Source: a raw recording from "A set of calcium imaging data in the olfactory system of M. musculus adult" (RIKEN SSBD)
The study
The authors use in vivo two-photon GCaMP imaging (Olympus FV1000) in adult mice to record sensory neuron cell bodies, their axon terminals in olfactory bulb glomeruli, and mitral/tufted (M/T) cell dendrites and cell bodies. They compare activity during nasal airflow and during odors at several dilutions.

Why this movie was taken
It is trial 3 at airflow rate 300 (probably mL/min) in field anterior1, one of repeated trials in a series that also includes rates 50, 100 and 200. It shows M/T cell dendrites in glomeruli; GCaMP variant not recorded. Both panels show the same 509 x 509 µm field. Left: fluorescence, lightly smoothed. Right: dF/F against the 0-9 s mean (4 µm blur): black no change, red +30%, yellow +80%, white +150% or more, blue -25%, cyan -50%. 104 frames, 0.429 s apart, 3-frame running mean, 0.0-44.2 s. Airflow times are not recorded; an onset near 13 s is only inferred from sampled trials of the series. No motion or bleaching correction; sniffs are not resolved, and fast flicker or banding may be aliasing.

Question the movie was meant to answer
Does M/T dendrite fluorescence change with nasal airflow at this rate, and if so where, when and in which direction?

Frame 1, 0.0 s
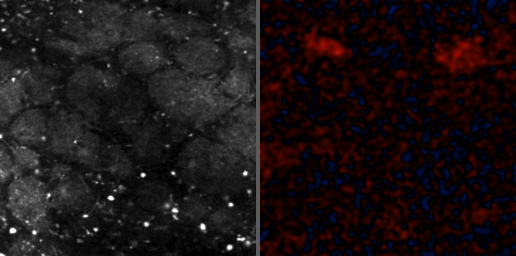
Each rounded, faintly fluorescent territory here is a glomerulus, filled by the GCaMP-expressing apical dendritic tufts of its mitral and tufted (M/T) cells. The thin dark borders between them are probably shells of unlabelled juxtaglomerular cells. In the mouse, axons of sensory neurons carrying the same odorant receptor converge on a glomerulus and release glutamate onto these tufts, and the depolarised dendrites admit calcium, which brightens GCaMP. Periglomerular and short-axon cells can inhibit the tufts and the sensory terminals, so a glomerulus may be driven up or down. Many sensory neurons also respond to mechanical force, to a degree that depends on their receptor [PMC13116878], so airflow without added odor could engage this circuit; the trial asks which glomeruli respond to it, and with which sign.

At this moment, well before the inferred airflow onset, most tufts sit near resting calcium, with only fine-grained noise around their own 0-9 s mean. Two separate tuft regions are slightly raised, by roughly 12-15% averaged over each tuft, as compact patches of glomerular scale. That patchiness suggests ongoing activity local to particular glomeruli, perhaps driven by breathing or ambient odor, or calcium still decaying from earlier activity; one frame cannot separate these. The small, very bright spots show no matching change and may be autofluorescent.

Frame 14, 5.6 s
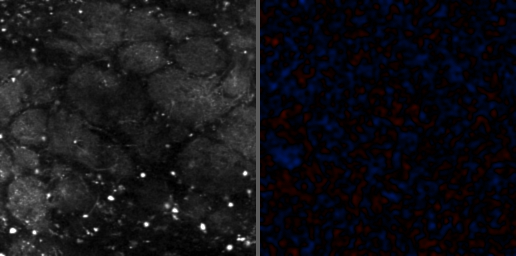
The M/T tufts show brief, glomerulus-specific calcium transients and then settle, still well before the inferred airflow onset. The two tuft regions raised at the start are back near their means within about 0.9 s. By then two others are up: a small glomerulus at the field's left edge, by roughly 15% across its tuft, and a fainter one toward the lower right, by under 10%. Both have largely faded by 1.7 s, and nothing comparable follows up to 5.6 s.

Each rise fills a compact tuft territory. In other work, gap junctions and glutamate spillover couple the M/T cells of one glomerulus (spillover from external tufted cells: PMC6709216), which probably explains this. The trigger could be breathing-driven sensory input or intrinsic bursting of external tufted cells. The running mean blurs the timing, and line-by-line scanning could split one shared event between glomeruli.

The left glomerulus now reads about 5% below its mean. Its own transient raised that mean, so this need not be inhibition.

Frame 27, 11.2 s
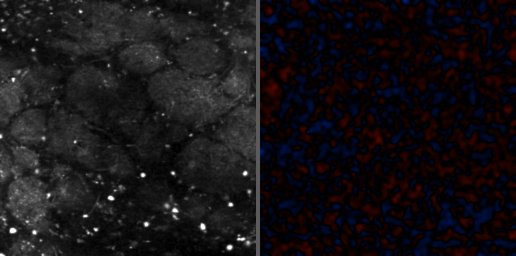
The M/T tufts are still active glomerulus by glomerulus before the inferred airflow onset, and no field-wide response has begun. Around 6.0-6.9 s one left-side glomerulus brightens faintly, by about 5-6% averaged over its tuft, and mostly fades by 7.7 s; a weak shared event among its M/T cells is likely, but it is only about twice the baseline noise.

The small glomerulus just below it stays about 8% under its mean through 7.3 s and returns to that mean by 8.6 s. My earlier baseline explanation is therefore incomplete, because its transient inflates the mean by only about 3% and a steady tuft would have stayed low. Its calcium must have risen again, through either renewed excitation or release from inhibition. It was already low at 5.6 s, before its neighbour's rise, so that rise did not start the dip, although the dip deepened alongside it.

A narrow strip near the left edge rises by about 10% at 9.4-10.3 s. It is not tuft-shaped and lies beside bright spots, so slight tissue movement is as likely as calcium in a single process. By 11.2 s most tufts are near rest.

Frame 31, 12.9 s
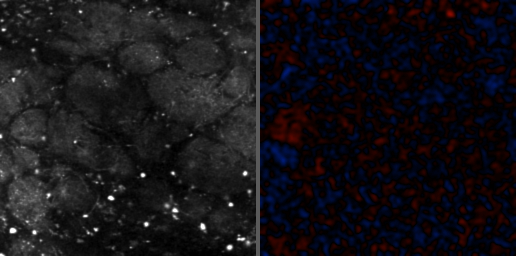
Two neighbouring left-side glomeruli drift in opposite directions, but weakly: one glomerulus's M/T tufts gain a little calcium while the small glomerulus just below loses some. The upper tuft rises from about 11.6 s and reaches only 6-7% above its mean at 12.4-12.9 s, about the size of its brief rise near 6.4 s. The larger glomerulus beside it does not change beyond noise. The small glomerulus falls to about 6% below its mean by 12.9 s, no deeper than its earlier dip, and baseline inflation by its early transient accounts for roughly half of that.

Unlike the earlier dip, this one develops with or after the neighbour's rise. That would fit inhibition between glomeruli through short-axon or periglomerular cells, though loss of its own sensory drive would look the same, and both changes are only two to three times baseline noise. Whole-territory changes argue against simple sideways drift, but a small focus shift could contribute.

The rise begins slightly before the inferred airflow onset and matches spontaneous events in size, so it cannot be called an airflow response; most other glomeruli stay near rest.

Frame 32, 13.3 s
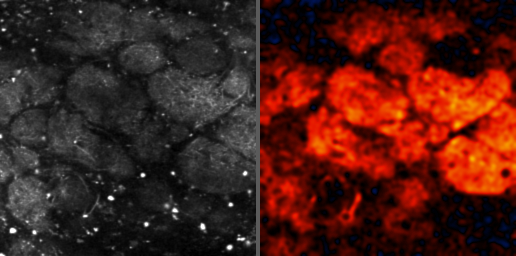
M/T tufts in most glomeruli now gain calcium almost together, the first field-wide response of the trial. Within one 0.43 s step, large glomeruli on the right and in the centre go from rest to about 30-40% above their means. Since each step brings only one new scan into the running mean, that scan's actual rise could be nearly three times larger. The timing fits the inferred airflow onset, and repeat trials at this rate rise at the same moment, so the response is locked to the protocol. Airflow probably excites many sensory axon types at once, mechanically or through a deeper sniff; trace odor in the air stream remains possible.

The response is selective: a round glomerulus at upper right and another at lower left stay near rest beside active neighbours, so their sensory input is probably weak or offset by inhibition. The left glomerulus that had crept up by 12.9 s hardly moves, at about 8%, so its small earlier rise does not grow into this response. A thin process beside the quiet lower-left glomerulus brightens, probably a dendrite carrying calcium. Unchanged bright spots and mostly dark borders argue against a general brightness shift.

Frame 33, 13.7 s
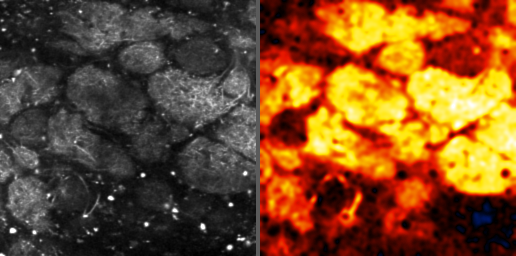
Airflow-timed excitation is still building across the M/T tufts: calcium more than doubles, to about 70-110% above the mean in most large glomeruli, and is highest on the right. Because the running mean spreads a sudden step over three scans, a jump that then held would add two equal steps. The lower-right glomerulus nearly does so (about 40, then 50 points), but the right-hand one adds about 40 and then 70, so its calcium probably went on climbing into a second scan. The upper glomeruli, only about 15% up at 13.3 s, gain about 60 more and catch up; they are scanned earlier in each frame, so the onset had probably largely missed them in the first scan.

The response stays selective. The left glomerulus active before onset stays at only about 10%, while the small one below it, which had dipped, now rises by about 60%. Its earlier low calcium therefore did not prevent recruitment. The lower-left glomerulus is still quiet inside as thin processes around its rim brighten, probably dendrites of other, active M/T cells. The upper-right glomerulus gains only about 20%, possibly weak activation or out-of-focus light from its neighbours.

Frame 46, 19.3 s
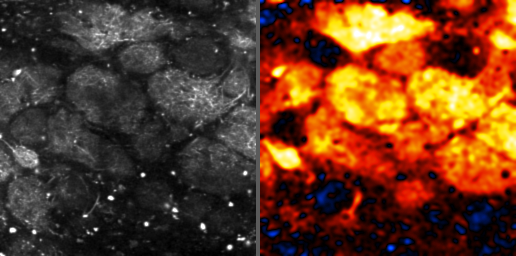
Airflow-timed excitation peaks across the M/T tufts near 14.2-14.6 s, reaching or exceeding 150% in the upper and right-hand glomeruli and about 130% in the centre, then falls mainly until about 17.6 s, with a small rebound in the centre and right by 18.9 s. Each glomerulus keeps its own time course: the large upper one stays above 100%, several central and right-hand ones drop to roughly half their peak, and the lower-left edge glomerulus is almost back to rest. A shared stimulus offset with uniform GCaMP decay would not sort them this way. Sensory input probably adapts differently in each glomerulus, as glutamate imaging during odors has shown [PMC8059884], with local inhibition adding to it. The small left glomerulus holds near 140% until about 18 s, with a bright process, probably a dendrite, leading into it.

The quiet lower-left glomerulus rises briefly by 5-10% near 14 s and then sinks to about 5-10% below its mean, while a process on its rim stays raised. That suggests weak lateral inhibition or lost tonic input, though a focus shift could contribute. The upper-right glomerulus reaches about 65% and returns to rest; its borders brighten by a similar 40-90%, so out-of-focus light may explain much of that.

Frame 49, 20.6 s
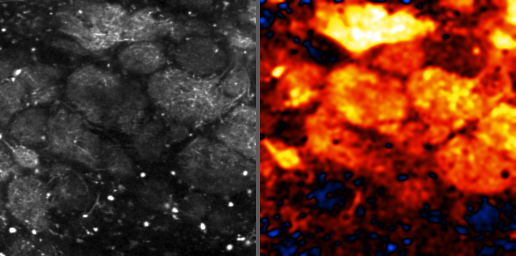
The M/T tufts keep losing calcium in most responding glomeruli, while the large upper glomerulus holds above 100% and gains from about 105% to 115%. Its tufts therefore still receive strong drive, so lingering GCaMP signal alone is an unlikely explanation. The central and right-hand glomeruli slip from roughly 75-90% to 50-65%. Sensory adaptation or feedback inhibition probably contributes. The opposite directions need not mean opposite drive, however: if the tufts follow a breathing rhythm that the scan undersamples, upper and lower scan lines catch it at different phases and appear to drift out of step. The small left glomerulus, which had held on longest among its neighbours, drops to about 75%.

The weakly responding glomeruli also differ. The left one active before onset stays a few percent above its mean, so it shows no clear suppression. The quiet lower-left glomerulus stays about 7-10% below, and a dim territory at lower right is similarly low and steady. Two separate compact dips fit mild sustained suppression, or loss of tonic input, but a small focus shift remains possible in these dim areas.

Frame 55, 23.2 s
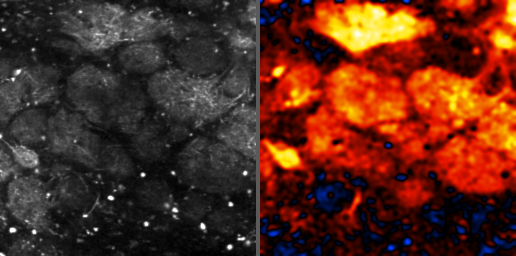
The M/T tufts pass through a slow rise and fall that is probably a fast rhythm seen through a slow scan. The large upper glomerulus crests first, at about 120% near 21.0 s, the central and right-hand ones at 70-80% near 21.9 s, the small left one near 22.3 s and the large lower-right one near 22.5 s. This crest follows scan order down the field, as expected if tufts pulse at about 2 Hz and each 0.43 s scan samples the upper and lower lines at different phases. Breathing or a pulsed air stream would give such a rhythm, so the rise is not good evidence for a slow return of drive.

Some glomeruli also fall for good. A small one near the right edge drops from about 35% to 12%, while a process beside it stays raised. The round one beneath the large upper glomerulus drops from about 40% to 17%. The large upper glomerulus sags to about 90%. Neighbours losing so much calcium while others keep more than half of theirs fits local adaptation or inhibition better than one common stimulus offset.

The quiet lower-left glomerulus remains 7-10% below its mean, but the lower-right dip becomes shallow and patchy, which weakens the case for sustained suppression there.

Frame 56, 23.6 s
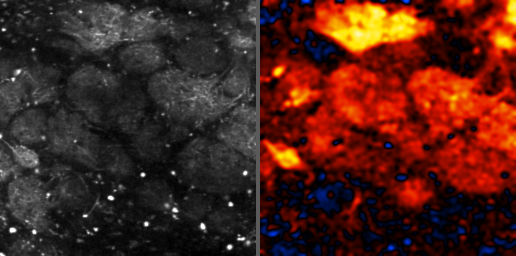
The M/T tufts lose excitation across the central and right-hand glomeruli, which fall from about 45-55% to 25-40% above their means in one step. This takes them well below the last trough near 20.6 s, so they are losing more than the apparent slow wave. Sensory drive is probably weakening, with adaptation or feedback inhibition adding to it. Airflow ending about 10 s after its inferred onset is possible, but unrecorded.

The loss is shared but unequal. The large upper glomerulus slips from about 95% to 80% and the small left one from about 85% to 68%, losing a sixth to a fifth of their signal where the central ones lose about a third, so their drive or inhibition differs, their calcium clears more slowly, or they were scanned at another moment. Two others move the opposite way: a small lower-central glomerulus gains 3-4 points, and the left one active before onset rises from about 7% to 11%. Release from inhibition would fit, but one such small step could be noise.

The quiet lower-left glomerulus stays about 10% below its mean, with no sign yet of recovering as its neighbours fade.

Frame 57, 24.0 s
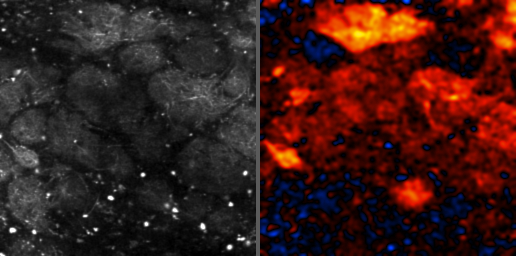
The M/T tufts of most responding glomeruli lose drive together, as calcium in the central and right-hand ones falls from about 25-40% to 15-25% above the mean. The large lower-right glomerulus nears rest at about 10%, and the large upper glomerulus falls steeply, from about 80% to 53%, as the small left one slips to about 53%. So broad a loss favours withdrawal of shared sensory drive, possibly airflow ending, over local adaptation alone. As the right-hand tuft dims, thin processes stand out at 40-50%, probably dendrites whose calcium clears more slowly.

The small lower-central glomerulus gains again, to about 32%, and the left one active before onset climbs from about 11% to 17%. Each step adds a different scan to the running mean, so successive gains in two separate tufts make the noise explanation I allowed at 23.6 s less likely. Their M/T cells are probably released from inhibition as their neighbours quieten, or answer the end of the stimulus, though late sensory input is possible.

The quiet lower-left glomerulus's dip becomes shallower and its rim process fades, perhaps an early return toward rest.

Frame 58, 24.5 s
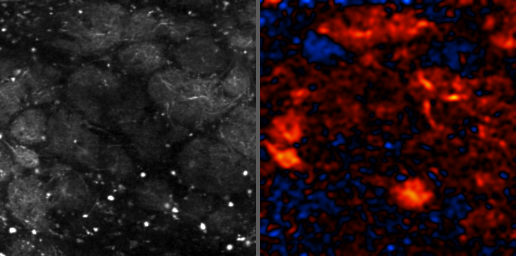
The shared drive to the M/T tufts keeps collapsing, and the large upper glomerulus loses about two thirds of its remaining signal in one step, from about 53% to 18% above its mean. Because the running mean softens steps, its newest scan may already be near rest. Clearance this fast weakens the slow-clearance option I raised at 23.6 s: its long plateau was probably maintained by ongoing input. The central tufts approach rest, while thin dendrite-like processes on the right hold at 40-50% and outlast the tuft around them.

Meanwhile the left glomerulus active before onset rises from about 17% to 25% across its tuft, and the small lower-central one gains slightly to about 35%. Two separate glomeruli rising as the others fall fits release from inhibition, rebound, or a response to the end of the stimulus, such as juxtaglomerular cells show at odor offset [PMC3578271]; delayed sensory input is also possible. The upper-right glomerulus slips about 5% below its mean and a dim territory beside the large upper one sinks to about 11% below, so quietening neighbours do not release every glomerulus.

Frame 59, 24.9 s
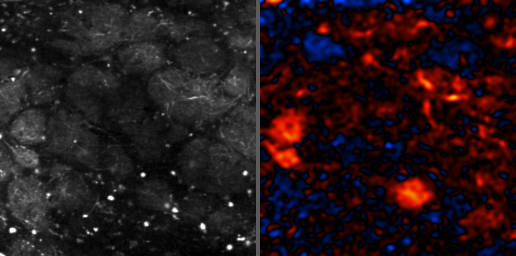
The shared excitation of the M/T tufts is almost gone. The large upper glomerulus falls again, from about 18% to under 10% above its mean, and the central tufts sit within a few percent of theirs. This supports the reading that the upper tuft's calcium dropped sharply and the running mean spread the fall over several steps, as expected if sustained sensory drive was withdrawn.

The late activity now stands apart. The left glomerulus active before onset gains to about 30% and more evenly across its tuft, while the small lower-central one stops climbing and holds near 35%. Their separate time courses suggest local release from inhibition, rebound or delayed input rather than one common event. The small left glomerulus fades more slowly, from about 40% to 34%, so it probably still receives drive.

The dim territory beside the large upper glomerulus stays about 11% below its mean even with that neighbour quiet, so ongoing inhibition from it is a less likely cause; lost tonic drive, bleaching or a focus shift remain possible.

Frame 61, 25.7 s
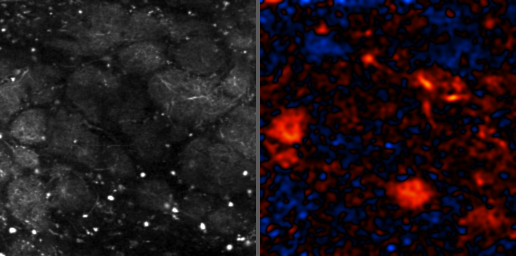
The airflow-timed excitation of the M/T tufts has nearly ended, and its last clear holdout, the small left glomerulus, now gives way. It drops from about 34% to 18% above its mean, mostly in the last step, so the drive I suggested at 24.9 s is probably fading. The large upper glomerulus settles close to rest, and the quiet lower-left one is back at its mean.

The late-active glomeruli do not follow. The left one active before onset holds near 30%, and the lower-central one slips only to about 31%. Holding this level for about a second, while other tufts cleared quickly, suggests continuing input or intrinsic bursting rather than a single brief rebound spike.

Thin processes in the right-hand tuft remain near 40-50%, barely dimming as the tuft around them fades. Slow calcium clearance alone now looks less convincing: continued firing of a few M/T cells would fit, but so would a slight focus shift. The upper-right glomerulus stays about 7% below its mean, with no recovery.

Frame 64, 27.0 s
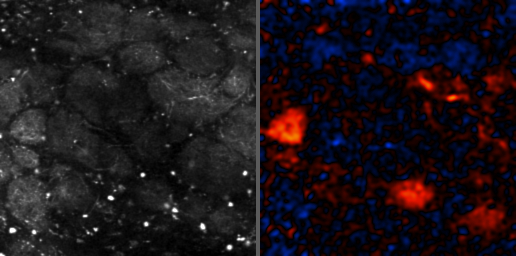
The M/T tufts have lost most of their airflow-timed excitation, and activity has narrowed to a few glomeruli. The left one active before onset strengthens from about 29% to 36% across its tuft, while the small one below it drops from about 18% to near rest by 26.2-26.6 s and only starts back by 27.0 s. This pair also diverged just before onset. Lateral inhibition could explain that, but here the lower tuft was already falling, so fading drive is at least as likely. A rise this late suggests fresh excitation or bursting, not leftover GCaMP signal.

The lower-central glomerulus slips to about 26%, and a lower-right territory that sat below its mean during the shared response is now at about 15%, another late riser.

The round glomerulus beneath the large upper one passes about 7% below its mean, joining its low neighbours. This may be a post-excitation undershoot from adapted sensory input or lingering inhibition. The dips are confined to a few territories and the large upper glomerulus stays within about 2% of its mean, so general bleaching is a weak explanation; a small focus shift may contribute.

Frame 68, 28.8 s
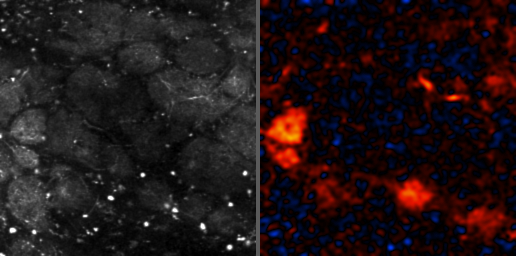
The M/T tufts of the small left glomerulus become active again, this time together with the neighbour above it. The small tuft climbs from roughly 11% to about 30% above its mean by 27.9 s and then holds, while the upper tuft rises to about 45% instead of falling. My suggestion at 27.0 s that lateral inhibition drives this pair apart is therefore weakened; fading and renewed drive to the lower tuft explains its dip more simply. Fresh sensory input or bursting of external tufted cells could supply that drive.

Late activity remains local. The lower-central glomerulus holds near 30%, and the lower-left glomerulus that stayed quiet and then dipped during the shared response now rises to about 13%. The same tuft has thus gone from below its mean to above it, which fits release from inhibition, rebound or late input, and shows that its M/T cells can be excited.

Meanwhile the low tufts of the upper field recover and approach their means by 28.8 s. Bleaching would not reverse this way, so their dip was probably a post-excitation undershoot or lingering inhibition, though a focus shift that returned remains possible.

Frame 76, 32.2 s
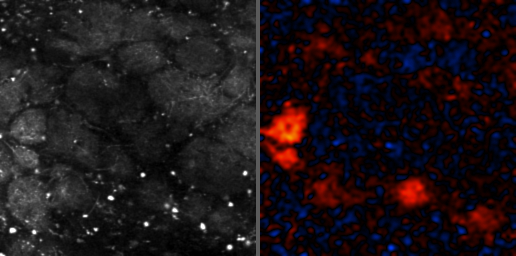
The M/T tufts of the small left glomerulus now switch off and on again while the neighbour above stays active. The small tuft falls from about 29% above its mean to roughly 10% by 30.5 s, then recovers to about 26% by 32.2 s; the upper one peaks near 48% at 29.6-31.3 s and starts down, to about 37%, as the lower one returns. Intermittent drive or bursting confined to the lower tuft fits this better than inhibition mirroring its neighbour, though aliased breathing could shape the rhythm. The lower-central glomerulus weakens slowly, from about 31% to 23%, while the formerly quiet lower-left one holds near 13%.

The thin processes in the right-hand tuft drop from about 35% to 10%, so their M/T cells have probably stopped firing, though a focus shift could also dim them. A small glomerulus near the right edge fades from about 15% to rest.

Two round upper glomeruli rise by a few percent to or just above rest, then dip about 5% below it again. A single post-excitation undershoot, my explanation at 28.8 s, is therefore insufficient: fluctuating tonic drive, recurring inhibition or repeated small focus shifts are possible, and changes this small are near the noise.

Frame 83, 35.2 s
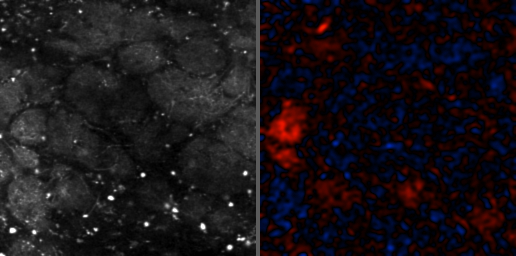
The late activity in the M/T tufts is now fading, though each glomerulus declines on its own schedule. The left glomerulus active before onset slips from about 37% above its mean to around 20%, fastest in the first second. The small one below it drops from about 26% to 9% by 33.9 s, then edges back to about 14%. The lower-central tuft declines steadily, from about 23% to 8%, and the lower-right territory weakens late, to about 7%.

The large upper glomerulus cleared much faster near 24.5 s, so GCaMP decay alone probably does not set this slow pace. Dwindling sensory input or bursting that winds down separately in each glomerulus fits better, although calcium clearance may differ between tufts.

A short process near the upper left edge brightens from about 33.0 s to roughly 25% and stays raised, through calcium in a dendrite or a slight focus shift. The formerly quiet lower-left glomerulus eases from about 12% to 6% but stays above its mean, so its late excitation is also running down. The round upper glomeruli fluctuate about 3-5% below theirs, so their low state recurs without strongly active neighbours.

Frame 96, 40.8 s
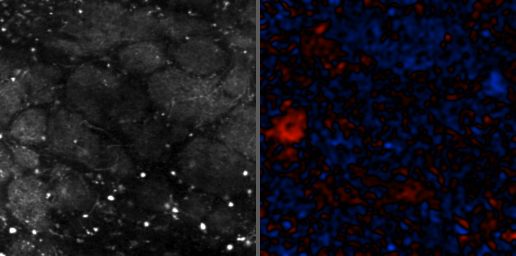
The M/T tufts of the small left glomerulus go through two more brief local episodes: calcium climbs from about 14% to 20% at 35.6-36.0 s, eases, touches 23% at 37.8 s, then falls almost to rest by 39.1 s. The steady fading I described at 35.2 s was therefore premature for this glomerulus. The neighbour above stays near 20%, apart from a small dip to 16% at 37.8 s, and eases to about 15% by 40.8 s. Its persistence while the lower tuft switches off again favours separate drives or bursting, although the brief dip when the lower tuft was high leaves room for weak mutual inhibition.

The other late-active tufts decline unevenly. The lower-right territory loses its faint rise after 39.1 s, the lower-left one touches 11% near 36.5 s and falls to about 3%, and the lower-central tuft weakens to about 5%, so their residual excitation is running out. The process near the upper left edge dims to about 10%, returns to 22% at 39.5 s and dims again.

A small glomerulus near the right edge, excited during the inferred airflow, sits about 11% below its mean by 40.8 s, as much of the upper field dips about 3-6%. Reduced tonic input could explain this, but so could bleaching or a focus shift.

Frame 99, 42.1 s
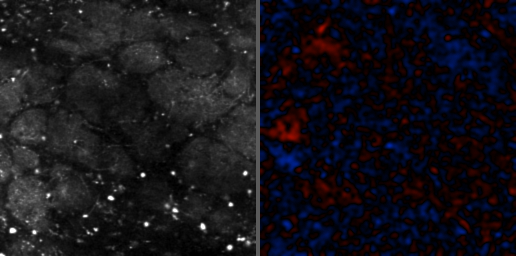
The M/T tufts return toward rest in the late-active glomeruli, while weak local shifts continue elsewhere. The left glomerulus active before onset eases from about 15% above its mean to 9% and becomes patchier, and the lower-central one nearly reaches rest. The small left tuft slides from about 4% above its mean to 3% below by 41.6 s, then to about 8% below. Because its neighbour is weakening at that point, stronger inhibition from it is an unlikely cause; a pause in the small tuft's own drive fits better, although its early transient inflated its mean by about 3%.

An upper-left territory stays faintly raised, gaining only a few points around the process that brightened near 33 s, perhaps through weak new input. The small right-edge glomerulus recovers from about 11% to 4% below its mean, and the round glomerulus beneath the large upper one returns to its mean, so bleaching, which I allowed at 40.8 s, cannot be their main cause. The upper-right glomerulus does not recover and stays about 6% below. Fluctuating tonic input or a small reversible focus shift remains possible.

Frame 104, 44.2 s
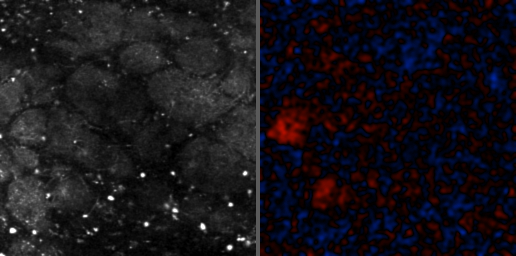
The M/T tufts end the trial with weak, local activity. The left glomerulus active before onset reverses its decline, filling in from a patchy 9% to about 14% above its mean by 43.8 s. The small one below dips deepest near 42.5 s, by about 10%, and returns to its mean by 43.3 s while that neighbour strengthens. This further weakens lateral inhibition between them as the explanation and favours separate, intermittent drives.

The round lower-left glomerulus also climbs again, from about 4% at 42.5 s to 11% by 43.8 s, as a compact tuft. It is the one that stayed quiet and then dipped during the shared response and was active near 29-32 s, so its M/T cells can be excited repeatedly, and airflow probably failed to drive them or mildly suppressed them. Late input or external tufted cell bursting could be the source.

The upper-left territory fades, and the upper-right glomerulus moves from about 6% below its mean back toward it. No new field-wide response appears, so the trial's only shared excitation remains the one from about 13 to 25 s, consistent with the inferred airflow.

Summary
Each glomerulus collects axons of sensory neurons that, in the mouse, share one odorant receptor; their glutamate depolarises the M/T tufts, calcium enters, and GCaMP brightens. Before about 13 s, single glomeruli showed weak local transients (12-17% at 0-1.3 s; 5-7% near 6.4 and 12.4-12.9 s), probably from breathing-driven input or intrinsic bursting. At 13.3 s most tufts gained calcium almost together, reached or exceeded 150% in the upper and right-hand glomeruli near 14.6 s, then decayed at different rates, probably because adaptation and local inhibition differ. The large upper glomerulus stayed above 100% until about 21.9 s. The rise and fall near 21-22 s crested in scan order down the field, as an undersampled rhythm of about 2 Hz would, so it was probably breathing or pulsed air rather than renewed drive. Excitation collapsed between 23.6 and 24.9 s, as if shared sensory drive was withdrawn. A few glomeruli stayed weak or dipped by 5-10%. Afterwards activity was local: the left glomerulus active before onset rose to about 48%, the small one below it switched on and off, the lower-central one faded slowly, and the quiet lower-left one rose to about 13%. No second field-wide response followed by 44.2 s.

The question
This movie answers partly. M/T dendrite fluorescence clearly changed, mainly upward, across most glomeruli from 13.3 to about 25 s (13.7 s frame; decline at 24.0 s). The change was selective: the left glomerulus active before onset gained only about 10%, the upper-right one reached about 65% but no more than its borders, and the lower-left one dipped 5-10% from about 16 s. That dip is less certain because a focus shift could contribute, though it recurs in the other trials at this rate. Those three trials also share the onset, the collapse near 24 s and the late rises of the left, lower-central, lower-right and lower-left glomeruli, so both the shared response and the later local activity (28.8 s) follow the protocol. Valve times are still unrecorded, and a sniffing change or trace odor cannot be excluded. One trial cannot show dependence on flow rate; in single trials at lower rates the peak was similar, but the sustained part was smaller at 200 and gone by about 18 s at 50.

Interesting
1. Several territories with little airflow excitation became active as the shared response ended: the left glomerulus (from about 23.6 s), a lower-right territory low at 13.7 s and the lower-left one (28.8 and 44.2 s). At rate 50 the left one still rose only from about 24 s, long after its neighbours had quietened, which favours a response to airflow ending over release from active neighbours. The pattern is clear, the cause uncertain. Varying airflow duration would test an off response; blocking GABA receptors locally would test inhibition.

2. Thin processes in the right-hand tuft stayed bright until about 29 s, after the surrounding tuft faded, and did so more briefly or weakly in the repeat trials. A few M/T cells may keep firing, or their dendrites may clear calcium slowly. Moderately sure they outlast the tuft. Sparse labelling with somatic imaging, plus a structural marker for focus, would decide.

3. The small left glomerulus switched on and off repeatedly (26-39 s) beside a steadily active neighbour. Separate bursting seems likelier than mutual inhibition, with moderate confidence. Faster imaging with recorded breathing, and blocking glutamate receptors to remove sensory input, would separate bursting from breathing-driven input and aliasing.

